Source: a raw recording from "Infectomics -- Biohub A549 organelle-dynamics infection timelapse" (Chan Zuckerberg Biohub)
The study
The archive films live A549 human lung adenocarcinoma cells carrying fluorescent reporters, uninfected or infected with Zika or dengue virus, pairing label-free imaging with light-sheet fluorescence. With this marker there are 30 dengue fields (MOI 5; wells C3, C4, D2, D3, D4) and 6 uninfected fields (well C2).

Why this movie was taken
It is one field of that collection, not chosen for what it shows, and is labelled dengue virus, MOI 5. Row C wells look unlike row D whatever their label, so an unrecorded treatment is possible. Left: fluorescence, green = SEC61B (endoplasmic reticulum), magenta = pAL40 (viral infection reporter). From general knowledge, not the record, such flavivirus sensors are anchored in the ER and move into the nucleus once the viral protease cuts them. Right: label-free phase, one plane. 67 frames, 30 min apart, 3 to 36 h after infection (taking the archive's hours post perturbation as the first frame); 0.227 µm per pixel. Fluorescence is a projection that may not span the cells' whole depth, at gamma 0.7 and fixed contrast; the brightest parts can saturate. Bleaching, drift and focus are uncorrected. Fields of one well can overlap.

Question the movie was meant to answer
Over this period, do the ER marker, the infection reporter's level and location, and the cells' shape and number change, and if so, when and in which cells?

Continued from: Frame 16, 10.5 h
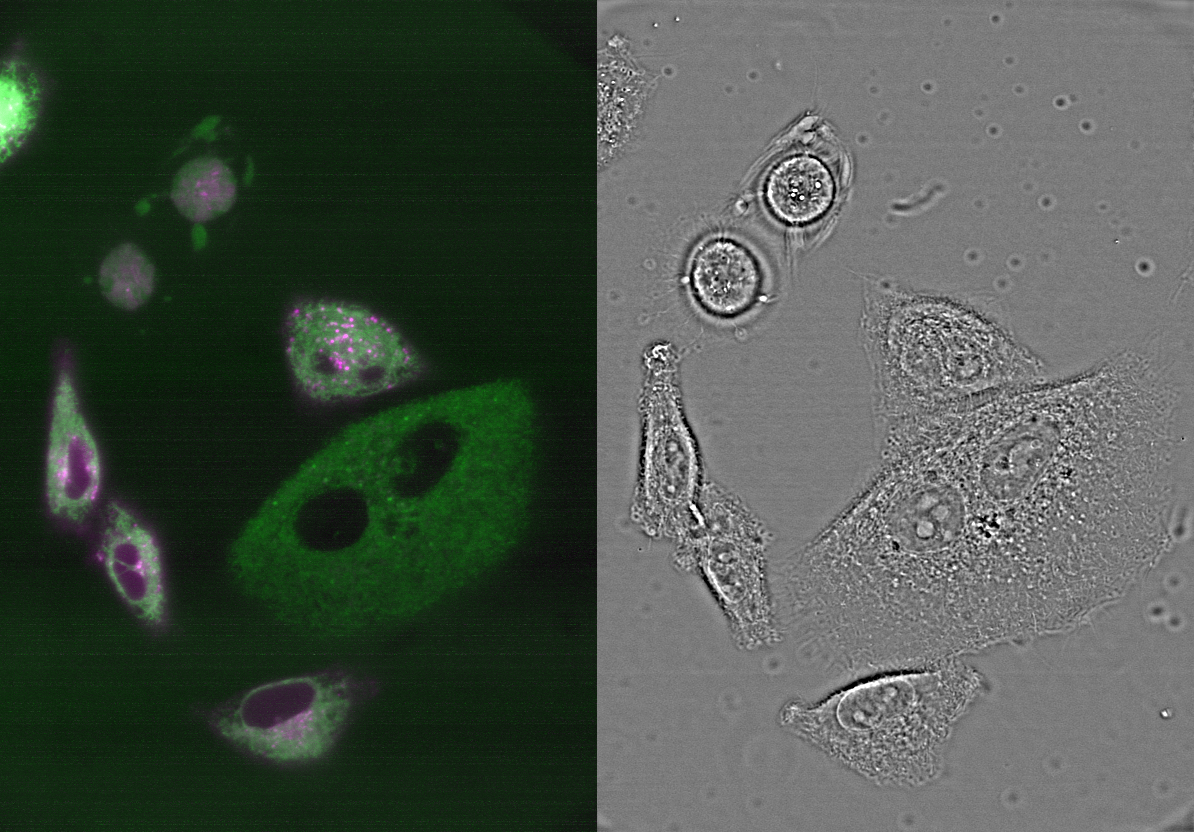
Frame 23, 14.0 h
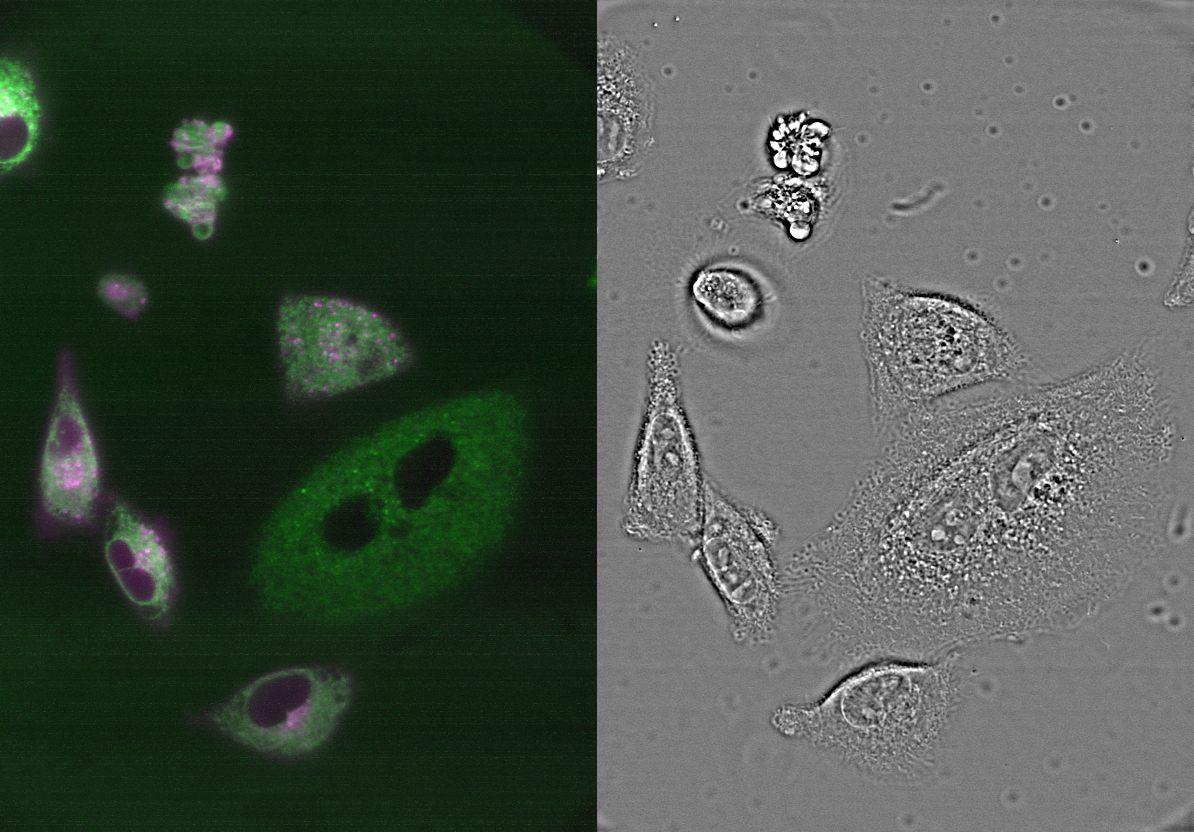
The second cell of the vesicle-rich pair has divided and its daughters have already collapsed. About 2 h after rounding it split into two bodies by 11 h, which respread by 11.5 h as adjoining daughters with one nucleus each. Their nuclei held diffuse SEC61B signal but less pAL40 than the cytoplasm, which argues against sensor cleavage. Both were blebbing at 12 h; one had contracted by 12.5 h and both were clusters of blebs by 13 h, some rimmed by SEC61B. Such persistent, near-synchronous collapse suggests apoptosis, probably from inherited stress or faulty mitosis; an infection-driven death is not excluded.

The first rounded cell has still not divided. It lost most of its tethers and by 13.5 h tilts as an out-of-focus oval, so it is probably lifting off; mitotic arrest or slow death could lie behind that.

The giant cell begins to pull its ER inward: its SEC61B-filled area falls from about 2,470 to 2,070 µm² between 10 and 14 h while a thin ER-poor margin stays attached.

The slender cell's daughters lost their refractile bridge. One keeps two nuclear lobes; the other's nucleus and pAL40 cluster appear to have swapped ends. No surviving cell shows clear nuclear gain.

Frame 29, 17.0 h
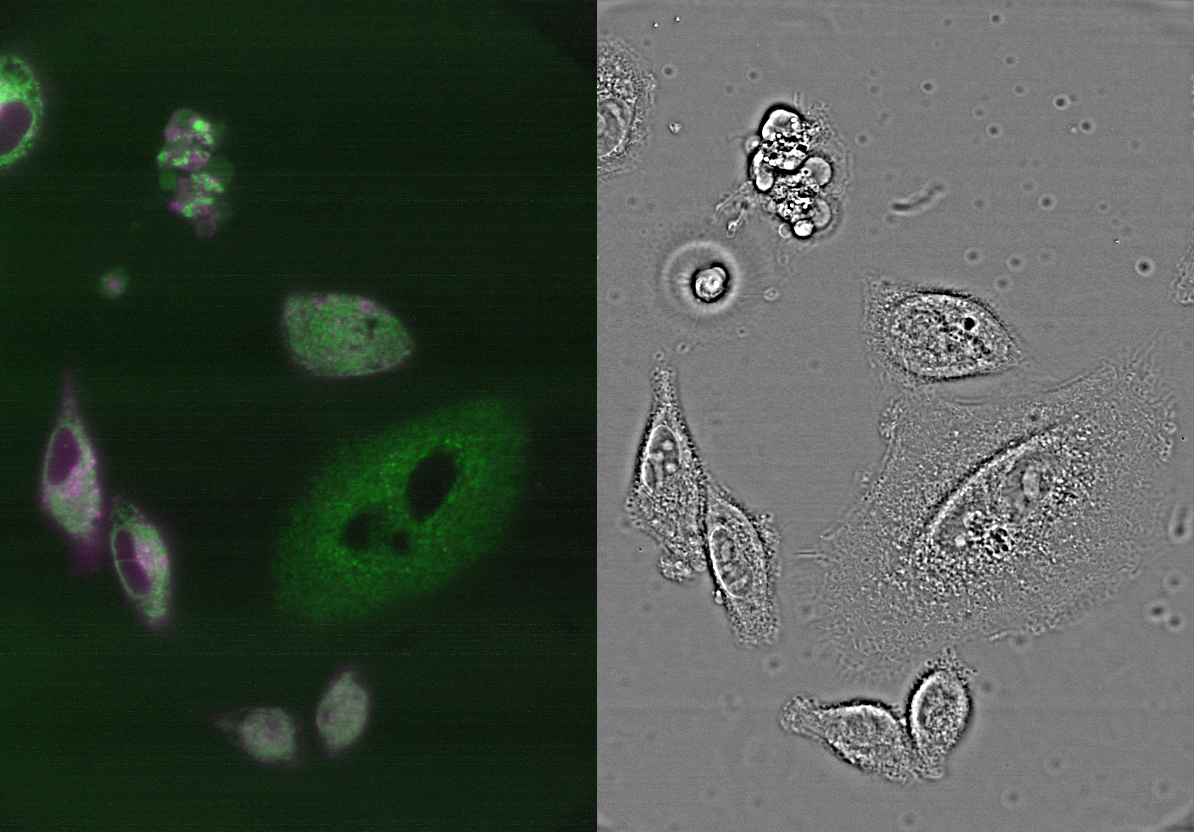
A third cell has completed mitosis. The single-nucleus cell below the giant one rounded by 14.5 h, with SEC61B membrane around an ER-poor centre, probably the spindle region. It had split by 15.5 h, and its daughters remain side by side and only partly spread.

The first rounded cell, still undivided, appears from 16 h as a small, dim sphere inside wide out-of-focus rings. It has probably lifted out of the imaged depth on its last tethers, so its apparent shrinkage and loss of pAL40 do not show that it has died. In the collapsed daughters, blebs swelled and SEC61B clumped apart from pAL40, suggesting ER fragmentation and late apoptosis.

The giant cell goes on retracting: its ER now fills about 1,790 µm², has a sharp thick edge and carries many SEC61B puncta, so the cell body is drawing up while its thin margin stays spread. Its dark vesicles gathered beside one nucleus, making a SEC61B-free gap. The puncta-rich cell bordering it became compact in the same way and lost most bright pAL40 spots; vesicle turnover, bleaching or focus could contribute. In one slender daughter the nucleus stands out as its pAL40 cluster fades, but no convincing nuclear gain indicates cleavage.

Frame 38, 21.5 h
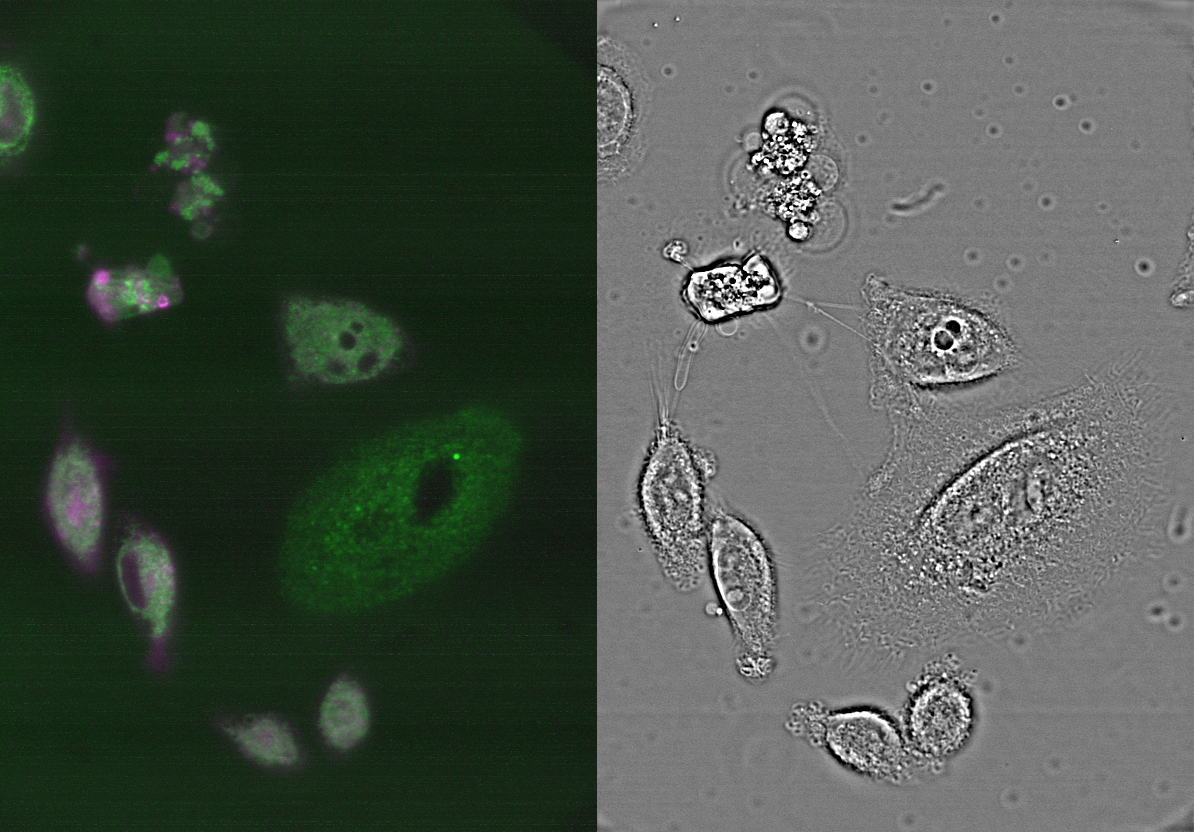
The first rounded cell enters apoptosis-like collapse after about 14 h of rounding without dividing. It stayed a small, out-of-focus sphere to 18.5 h, then by 19 h came back into view as a cluster of large blebs about 14 µm across, with strong pAL40 and SEC61B signal by 20 h. By 21.5 h it is a dense, angular body with the two markers patchily segregated. The blebbing resembles that of its partner's daughters and follows prolonged rounding, as when cells die in or after arrested mitosis. A newly arrived floating cell is a less likely alternative.

The nearby slender daughter withdrew its long front between 20.5 and 21.5 h, leaving fibres stretched toward that body. Its nucleus is now obscured in fluorescence but persists in phase, so overlap or focus suits better than pAL40 relocation. Its sister's nuclear partition has become indistinct, favouring a fold over two nuclei.

The compact cell's SEC61B-free vacuoles enlarged by 21.5 h, perhaps by fusion; two further dark areas beside them are its nuclei. The giant cell's ER area has shrunk to about 1,550 µm², and a bright SEC61B spot appeared beside one nucleus by 18.5 h, perhaps an ER whorl or aggregate. No nucleus shows convincing pAL40 gain.

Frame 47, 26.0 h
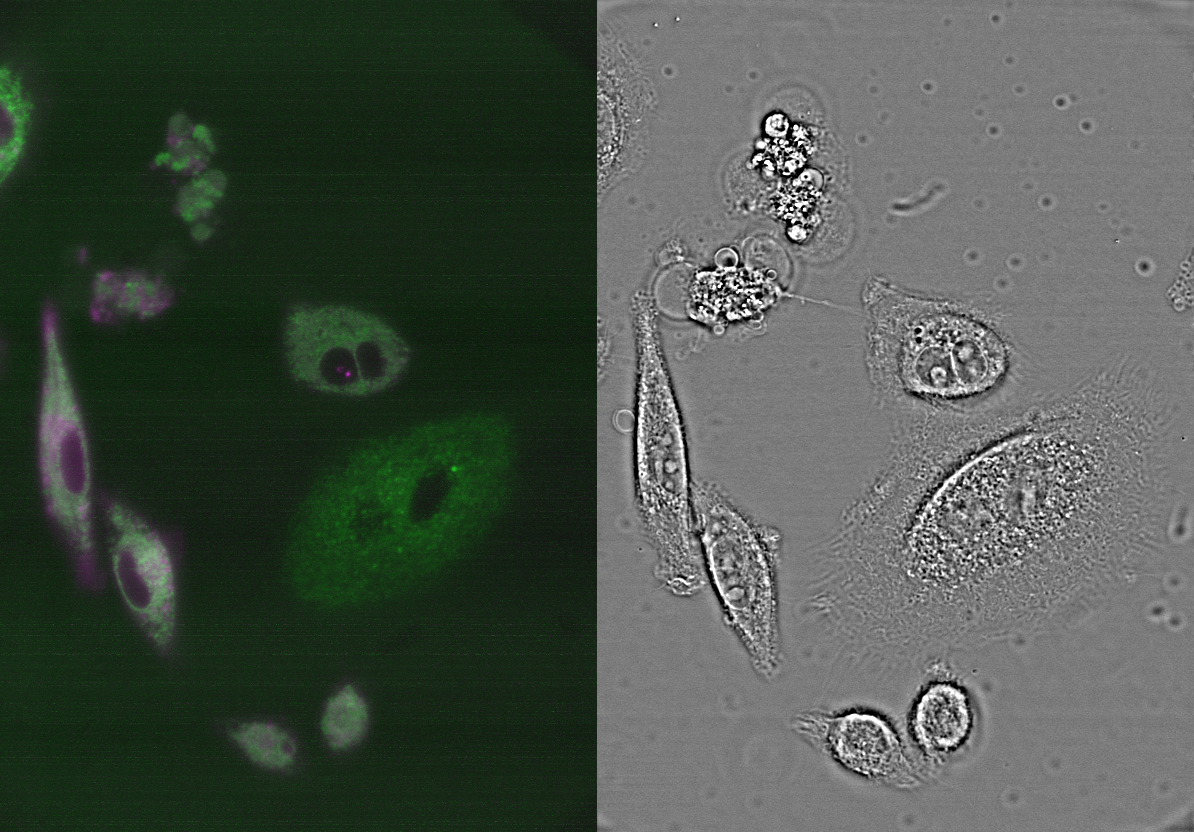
The first rounded cell has passed from blebbing to membrane failure: between 22 and 24 h its angular body broke into large, clear blisters, then lost refractility and dimmed in both markers. This fits the end of apoptosis, but its link to dengue remains untested.

The compact cell's large vacuoles shrank back to small dark vesicles by about 23 h. Its two nuclei came clearly into view from 23 h as SEC61B-free compartments with nucleolus-like bodies in phase. Their interiors stay low in pAL40. A bright pAL40 spot sits at the envelope of one nucleus at 23.5 h, and spots lie within its outline from 24.5 h. Similar spots lay within these nuclear outlines at 3 to 10 h, so they are not new and are unlike diffuse cleaved sensor; they may sit in the nucleus or in an envelope fold.

The contracted slender daughter re-extended from 23 h toward the dying body, with a pAL40-rich, SEC61B-poor tip. Its nucleus re-emerged holding somewhat more pAL40 than its sister's but still about half the cytoplasmic level, so flattening probably uncovered existing signal. The sister's nuclear partition reappeared around 23 h, so its fading was no proof of a fold. The giant cell's new vacuoles came and largely went as its ER area fell to about 1,390 µm².

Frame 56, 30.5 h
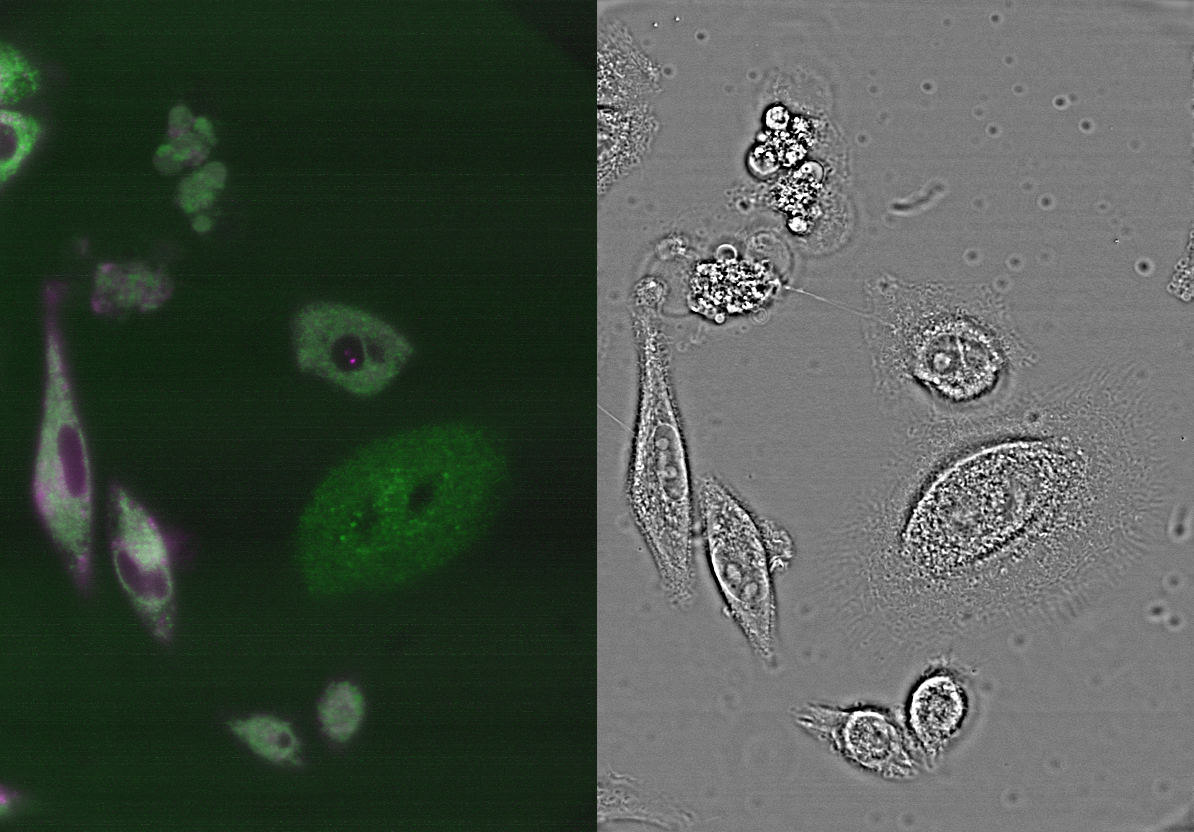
The edge cell has probably divided. It was flat at 28.5 h, its SEC61B-marked ER was packed into bright blebs at 29 h, and by 29.5 h two adjoining SEC61B-rich cells were respreading, one with a clear nucleus. An hour is about as fast as the slender cell's division here, and daughters often bleb at the end of mitosis. Because most of this happened out of view, a neighbour moving in remains possible.

The slender daughter nearest the dying body shortened by 27 h, reached it again by 28 h, then withdrew and re-extended between 30 and 30.5 h, so it repeatedly contacts this body without settling. Its sister's nuclear partition comes and goes as the cell changes shape, consistent with a fold. The sister's nucleus brightens slightly in pAL40 from 29.5 h, but SEC61B signal over it rises too, so overlying cytoplasm explains this better than cleavage.

The compact binucleate cell drew in its body, leaving a thin skirt, and briefly pushed out an ER-filled lobe at 30 h. Its bright pAL40 spots persist within one nuclear outline without diffuse filling. The giant cell's bright SEC61B spot faded to the level of other puncta by about 27 h. No surviving nucleus shows convincing pAL40 gain, so infection remains undetected.

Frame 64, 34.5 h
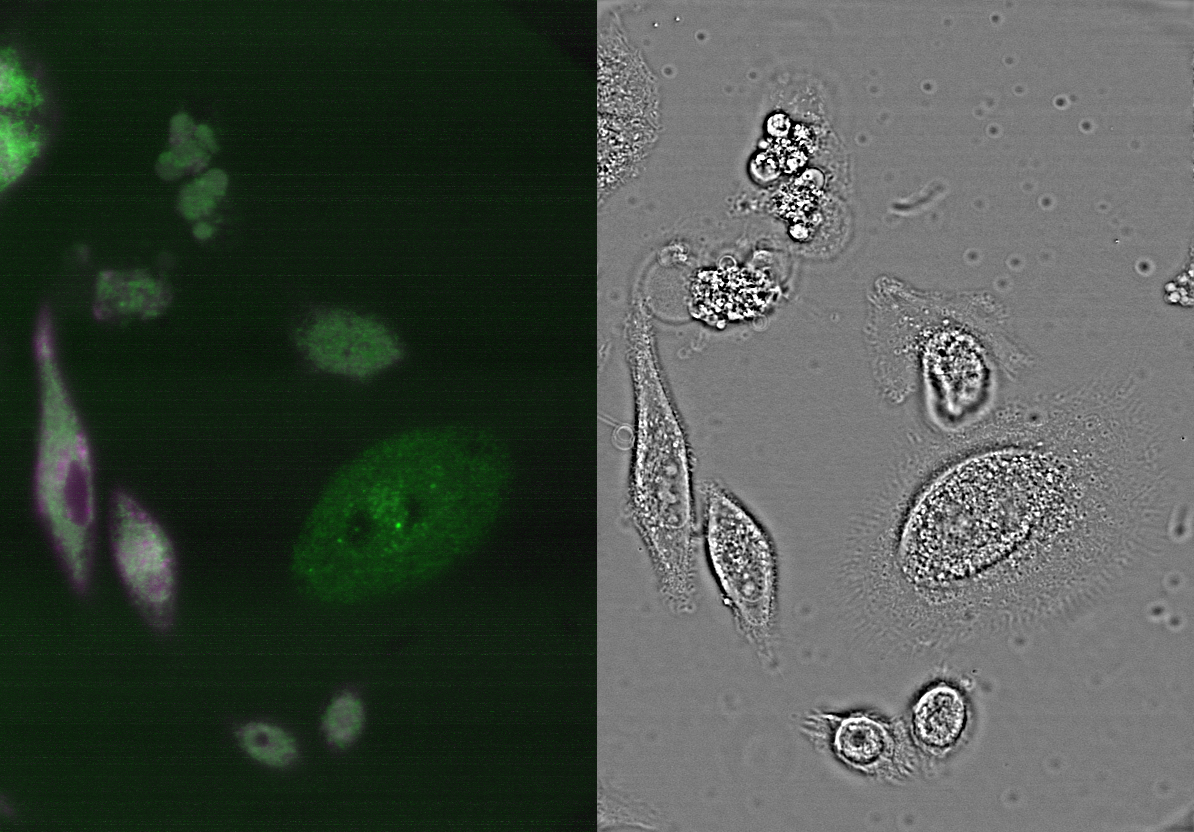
The compact binucleate cell is rounding further: its body thickened and lost its corners, leaving a broad thin skirt still attached. Its SEC61B-bounded nuclei became indistinct, and the paired pAL40 spots stayed with the shrinking nuclear outline until both vanished between 33 and 34 h. That suggests spots in, or tightly bound to, the nucleus rather than passing vesicles. Without blebs or chromosome detail, mitotic entry, stress contraction and early death all remain possible, and lifting out of the imaged depth could hide the nuclei.

In the slender daughter with the partitioned nucleus, the visible lobes shrank and disappeared under SEC61B signal by 33 h as the cell shortened. Nucleolus-like bodies persist in phase, so overlying ER probably masks the nucleus and pAL40 need not have left it. Its sister's nucleus stays pAL40-filled, much as before.

The lower sisters remain compact about 19 h after dividing, suggesting weak adhesion or stress. In the giant cell a new bright SEC61B focus appeared between the nuclei at 33 h, apart from the earlier, faded one, among puncta gathered there; it may be another ER aggregate formed as the cell body draws up. No nucleus gains pAL40, so infection remains undetected.

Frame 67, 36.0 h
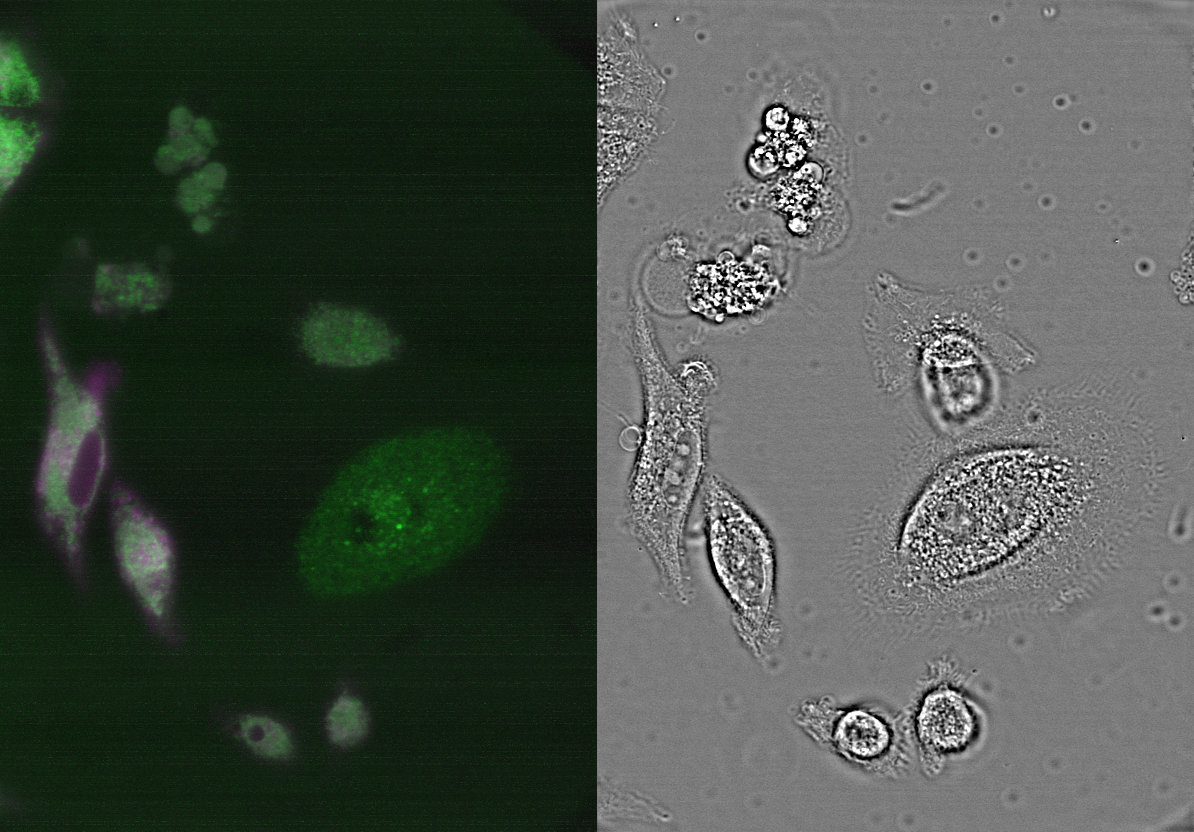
The slender daughter nearest the dying body is searching sideways: it puts out a pAL40-rich, SEC61B-poor protrusion from one flank at 35 h, loses it by 35.5 h, and raises a curled ruffle on the opposite flank at 36 h. Short-lived actin-driven fronts probably explain this, with the ER lagging behind. The same sensor pool outside the ER could account for its evenly filled nucleus, which looks longer and clearer as the cell broadens but stays at about half the cytoplasmic pAL40 level.

The compact binucleate cell has stalled rather than progressed. A line crosses its thick body in phase from 35 h, but the SEC61B signal stays undivided, so a fold is likelier than a furrow. Its skirt still ruffles, so it is alive.

The edge cells now meet at a clear boundary, supporting two separate cells. The lower sisters stay compact, though one extends new ruffles.

By 36 h this field has shown three clear divisions, one probable one, and three cell deaths, but no sensor cleavage. In a dengue field of another well (D3), nuclei fill strongly with pAL40 from about 9 to 11 h and in most cells by 15 to 19 h. Protease activity at that level is therefore absent here, although a failed, blocked or weak infection would look the same.

